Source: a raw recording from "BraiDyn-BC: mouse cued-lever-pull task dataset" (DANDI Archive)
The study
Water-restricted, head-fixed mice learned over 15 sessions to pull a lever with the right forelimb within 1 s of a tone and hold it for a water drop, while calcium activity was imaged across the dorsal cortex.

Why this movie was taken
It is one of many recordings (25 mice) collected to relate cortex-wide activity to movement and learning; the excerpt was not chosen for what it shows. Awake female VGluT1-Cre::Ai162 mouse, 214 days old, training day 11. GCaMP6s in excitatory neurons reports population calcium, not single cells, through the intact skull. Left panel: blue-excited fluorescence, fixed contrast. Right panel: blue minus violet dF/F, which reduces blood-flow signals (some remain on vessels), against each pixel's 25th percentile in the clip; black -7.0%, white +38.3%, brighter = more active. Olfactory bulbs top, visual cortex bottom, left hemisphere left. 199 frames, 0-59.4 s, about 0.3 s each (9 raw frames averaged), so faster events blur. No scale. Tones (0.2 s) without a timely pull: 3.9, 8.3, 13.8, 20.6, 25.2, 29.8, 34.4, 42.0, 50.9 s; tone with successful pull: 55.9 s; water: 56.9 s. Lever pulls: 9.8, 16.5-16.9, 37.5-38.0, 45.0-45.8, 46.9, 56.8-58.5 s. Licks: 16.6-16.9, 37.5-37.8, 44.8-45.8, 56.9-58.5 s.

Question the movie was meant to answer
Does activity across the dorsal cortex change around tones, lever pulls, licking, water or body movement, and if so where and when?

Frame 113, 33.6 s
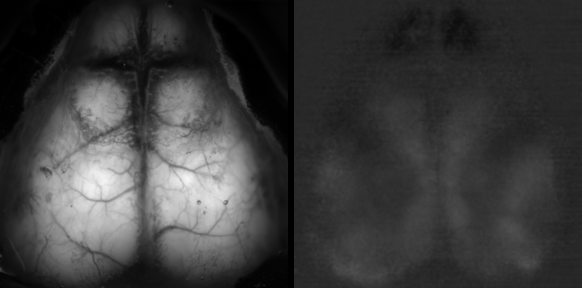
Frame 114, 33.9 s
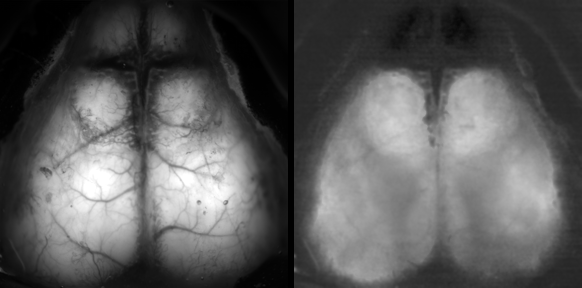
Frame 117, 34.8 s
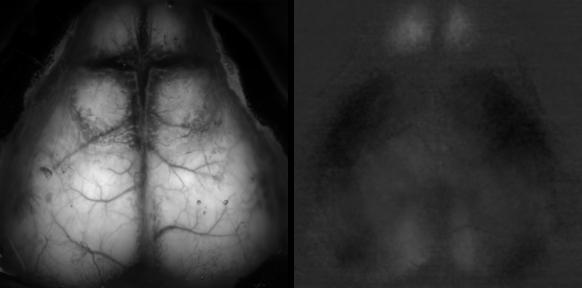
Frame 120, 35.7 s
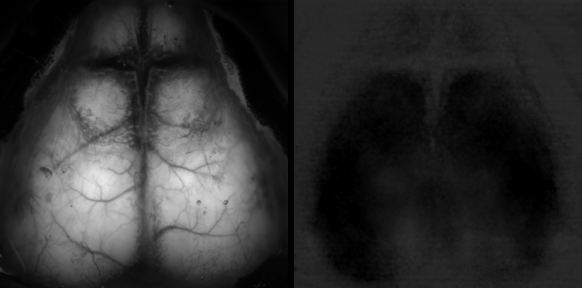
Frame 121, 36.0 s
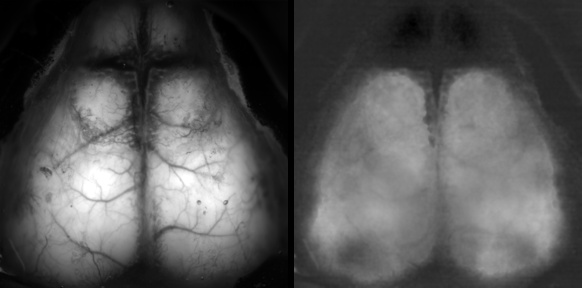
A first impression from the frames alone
Two near-global synchronous bursts 2.1 s apart, separated by the deepest trough, in an almost still mouse. Seen: at 33.9-34.2 s and 36.0-36.3 s nearly all dorsal cortex, including visual and retrosplenial areas, brightens within one 0.3 s frame, holds about 0.6 s and collapses. At 35.4 s most of it is at the bottom of the scale. The bulbs stay below reference at both onsets, there is no pull or lick, and the logged body load is low, so light drift or large movement is unlikely. The second burst is more even than the first and its retrosplenial strip is weaker, so it is not an exact repeat. Known: drowsy cortex can alternate globally between active and silent states, and some GCaMP6 lines show brief epileptiform events. Inference: this is either spontaneous state alternation or abnormal synchrony. The two would change how every burst in this dataset should be read.

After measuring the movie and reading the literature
Paired whole-cortex bursts in a quiet mouse
In a mouse that was barely moving, almost the whole upper surface of the brain lit up twice about two seconds apart with a deep lull between; similar single or repeated bursts appeared in four of five other recordings, probably reflecting ordinary low-arousal activity, though tiny unseen movements or abnormal firing were not ruled out.

First, what could not be tested: pupil, face video, 30 Hz frames and LFP were not available, so state, twitch and abnormal discharge cannot be separated decisively.

What is seen. At 33.9 s and again at 36.0 s almost all dorsal cortex brightens within one 0.3 s frame, stays bright for two frames and collapses. The cortical mean goes from 2% to 17.5%, falls to -5.4% and jumps to 15%. These are the clip's most widespread frames and its lowest trough. Raw blue shows the same shape, violet does not rise, and displacement is at most 0.08 px. Blood darkens the raw trough, but it survives correction. Could processing have made it? The per-pixel 25th-percentile reference sets the zero line and the display clips the trough, but neither can create a one-frame rise in raw blue. Averaging nine frames makes the onset look simultaneous and blurs the width.

Limits of the pairing. With three global bursts in a minute, two would fall this close in 19% of random draws. The first burst is intermediate: it correlates 0.80 with its partner and 0.80 with a frontal-lateral burst, and a stricter ratio moves it out of the global class. A missed tone lies between the two, and load around the second is average.

Does it repeat? Global bursts occur in 4 of 5 other movies at all three thresholds tried: one in each other session of this mouse, four or five in #122, eleven in #63, none in #109. Pooled, 21 bursts fall in low-load bins (0.3 against 1.0, p=0.002), and 10 without #63 still do (p=0.022), though not at the strictest threshold (n=7, p=0.09). Against a purely internal origin, 7 of 11 in #63 coincide with pulls (p=0.016) with measurable displacement; elsewhere pulls are at chance.

Reading. Spontaneous low-arousal synchrony is favoured (about 0.5). Unseen twitches are the main rival (0.3), and well supported for #63. Interictal-like activity (0.12) is less likely: published events favour antero-lateral cortex and usually spare visual cortex, and the authors report none, but their supplement could not be seen. Tone (0.05) and artefact (0.02) are unlikely.

What is left as new. The parts of the source paper read do not describe these bursts. The nearest paper opened, PMC10592480, reports strong cortical fluctuations at low-arousal rest. This is another example, in one more line and task. The claim that it changes how every burst in the dataset should be read is not supported: 13 frontal-lateral bursts have a different map and no link to low load. The deciding data, 30 Hz imaging and 100 Hz pupil and face video, are in the archive.

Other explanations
1. Small movement or arousal twitch, about 0.3. For: overall 9 of 21 global bursts lie within 0.45 s of a logged pull onset (4.6 expected, p=0.023), 7 of these in #63; brief whisking comes with subtle body twitches (PMC13326863). Against, for this pair: displacement at most 0.08 px, no pull within 1.4 s; 0 of 5 bursts in this mouse's three sessions are at a pull onset.
2. Interictal-like synchrony from the GCaMP line, about 0.12. For: over 10% dF/F, one-frame onset, bilateral, brief. Against: published events are largest antero-laterally and usually weak or absent in visual cortex; maps vary from burst to burst; the authors report none (Fig. S2). The 0.3 s averaging hides the true width, so this is not excluded.
3. Tone-linked, about 0.05. The first burst precedes the 34.4 s tone by 0.5 s and the second follows by 1.6 s. Yet bursts do follow missed tones at 8.3, 25.2 and 50.9 s within about 1 s, including the third global burst, so tones are not irrelevant in this clip.
4. Light, blood or motion artefact, about 0.02: no violet rise, bulbs not raised, displacement small.

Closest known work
Nearest: PMC10592480 (opened, passages). Pan-cortical calcium in awake mice. Same: strong fluctuations at quiet, low-arousal rest without evident movement. Differs: mainly anterior-lateral frontal, with anterior-posterior decorrelation, rather than single all-cortex bursts.
PMC5604087 (opened, passages): interictal-like wide-field events in GCaMP6 lines. Same: large, brief, bilateral. Differs: antero-lateral, mainly Emx1-Cre;Ai93; its tables have no Ai162; Slc17a7-Cre;Ai95 0/7, Slc17a7-Cre;Camk2a-tTA;Ai93 1/5.
PMC7758730 (opened, passages): global 3-6 Hz synchrony with disengagement. Differs: faster, a power measure.
PMC5401891 (opened, passages): wave events covering at least 50% of cortex, voltage imaging. Differs: recovery from barbiturate anaesthesia.
PMC7758068 (opened, passages): head-fixed mice often sleep. Differs: no wide-field calcium bursts.
PMC13326863 (opened, passages): brief whisking with body twitches. Differs: two-photon, auditory cortex.
Left as new: only the example in VGluT1-Cre::Ai162 mice during this task.

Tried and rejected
Onset order: unresolvable. Rhythm: none clear in the main movie; weak in #63 (0.15 at 1.8 s). Separate prominence cluster: prominences grade continuously in the main movie, by eye, not a formal test. Midline-vessel brightening as a marker of the movement type: I suspected it by eye and withdraw it; midline minus side overlaps between classes. "Global means no brain displacement": false, global bursts in #63 have 0.13-0.24 px. The criterion mislabels peaks whose reference frame was already active (other5 f105). Light drift, saturation and violet rise: rejected.

